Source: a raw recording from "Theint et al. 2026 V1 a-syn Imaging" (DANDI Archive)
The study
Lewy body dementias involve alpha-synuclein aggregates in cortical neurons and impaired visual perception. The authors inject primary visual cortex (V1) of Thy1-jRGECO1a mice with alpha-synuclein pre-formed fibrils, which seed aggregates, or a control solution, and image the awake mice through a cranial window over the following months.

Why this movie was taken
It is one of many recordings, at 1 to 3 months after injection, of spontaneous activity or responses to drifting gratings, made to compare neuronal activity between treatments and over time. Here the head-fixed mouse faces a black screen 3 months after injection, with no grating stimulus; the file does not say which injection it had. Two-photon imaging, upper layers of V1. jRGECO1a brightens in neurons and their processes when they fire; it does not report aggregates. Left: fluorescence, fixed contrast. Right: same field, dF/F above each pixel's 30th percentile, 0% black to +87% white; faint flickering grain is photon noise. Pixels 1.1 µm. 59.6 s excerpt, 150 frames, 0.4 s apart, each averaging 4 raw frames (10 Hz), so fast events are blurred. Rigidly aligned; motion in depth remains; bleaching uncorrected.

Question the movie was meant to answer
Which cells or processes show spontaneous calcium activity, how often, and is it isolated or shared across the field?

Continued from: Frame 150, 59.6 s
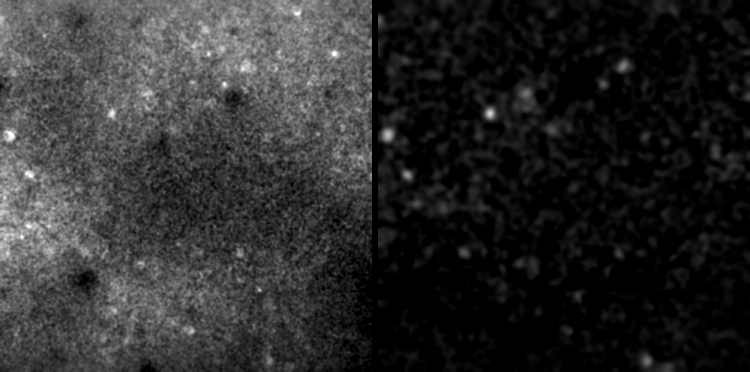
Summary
Neurons in upper V1 fire spontaneously through recurrent and probably arousal-related input. Each burst admits calcium, which jRGECO1a reports and then loses quickly (half in 110-180 ms in these mice; PMC6181368), so signals lasting over a second mean repeated spiking. The network was mostly sparsely active, re-recruiting some of the same cells. Two neighbours near the lower vessel, about 40 µm apart, fired together for the first four seconds and again at 4.8, 6.4, 10.4, 31.2 and 53.6 s, but split at 13.2 and 18.0 s; one is a ring-like soma. They are probably two cells with strongly but not fully shared drive.

Activity was broader at 6.4, 30.8, 50.0 (mainly one side), 53.6 and 56.8 s, usually breaking up within a second. The whole neuropil also brightened at 8.8 s, with few cells. Abrupt silences, with neuropil 10-20% below its usual level, came around 7.6-8.0, 22.4, 25, 35.6-36.4 (deepest), 42.0, 51.6, 55.6 and 58.0 s. More cells tended to be active when neuropil was high, but loosely: it rose with little focal firing at 36.8-38.0 s. In other recordings V1 neuropil is likewise much more coherent over distance than cells are (PMC5519560).

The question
This movie answers largely. Most active elements are about 10 µm across and several are hollow rings, so they are probably somata; neuropil, the axons and dendrites, fluctuates diffusely. By a threshold of 30% above the surroundings, about 60 sites were active at least once, roughly half of them only once, while the most recurrent showed about 5 to 11 separate episodes in the minute. Nearly a third of frames had no active site and the most at once was seven, so firing is mainly isolated. Co-activity nevertheless varied more than it would if each cell kept independent timing, so part of it is shared. No event recruited all cells. Counts are minimum values, since 0.4 s averaging and display saturation merge bursts. Depth motion is probably not a major cause of the changes: fixed fluorescent points kept their contrast through the field-wide rises and falls, apart from brief, slight losses of contrast in the first five seconds. Effects of alpha-synuclein cannot be judged.

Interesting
1. The field-wide neuropil silences and rebounds change by up to a fifth within one frame. The fixed fluorescent points do not follow, which argues against laser power or focus, and the change is probably too fast for blood flow. A brief pause in shared input is the likeliest cause; moderate confidence. Pupil, running and local field potential recordings, with a calcium-insensitive reference channel, would test it.

2. A cluster of spots beside the dim zone stays bright throughout. One also responds repeatedly (2.0, 4.4, 8.8, 30.8, 33.6 and 53.6 s), so it is probably part of a living, firing neuron; the others may be jRGECO1a trapped in lysosomes, which is known in these mice (PMC6181368), or autofluorescent lipofuscin. Spectral or lifetime imaging, then histology, could separate these.

3. Neuropil activity can favour one side: the lower-vessel side at 50.0 s, the upper-vessel side at 51.2 s. This could reflect input shared over a few hundred micrometres or less. Low to moderate confidence; wider-field imaging with the same indicator would show whether such patches travel or stand.

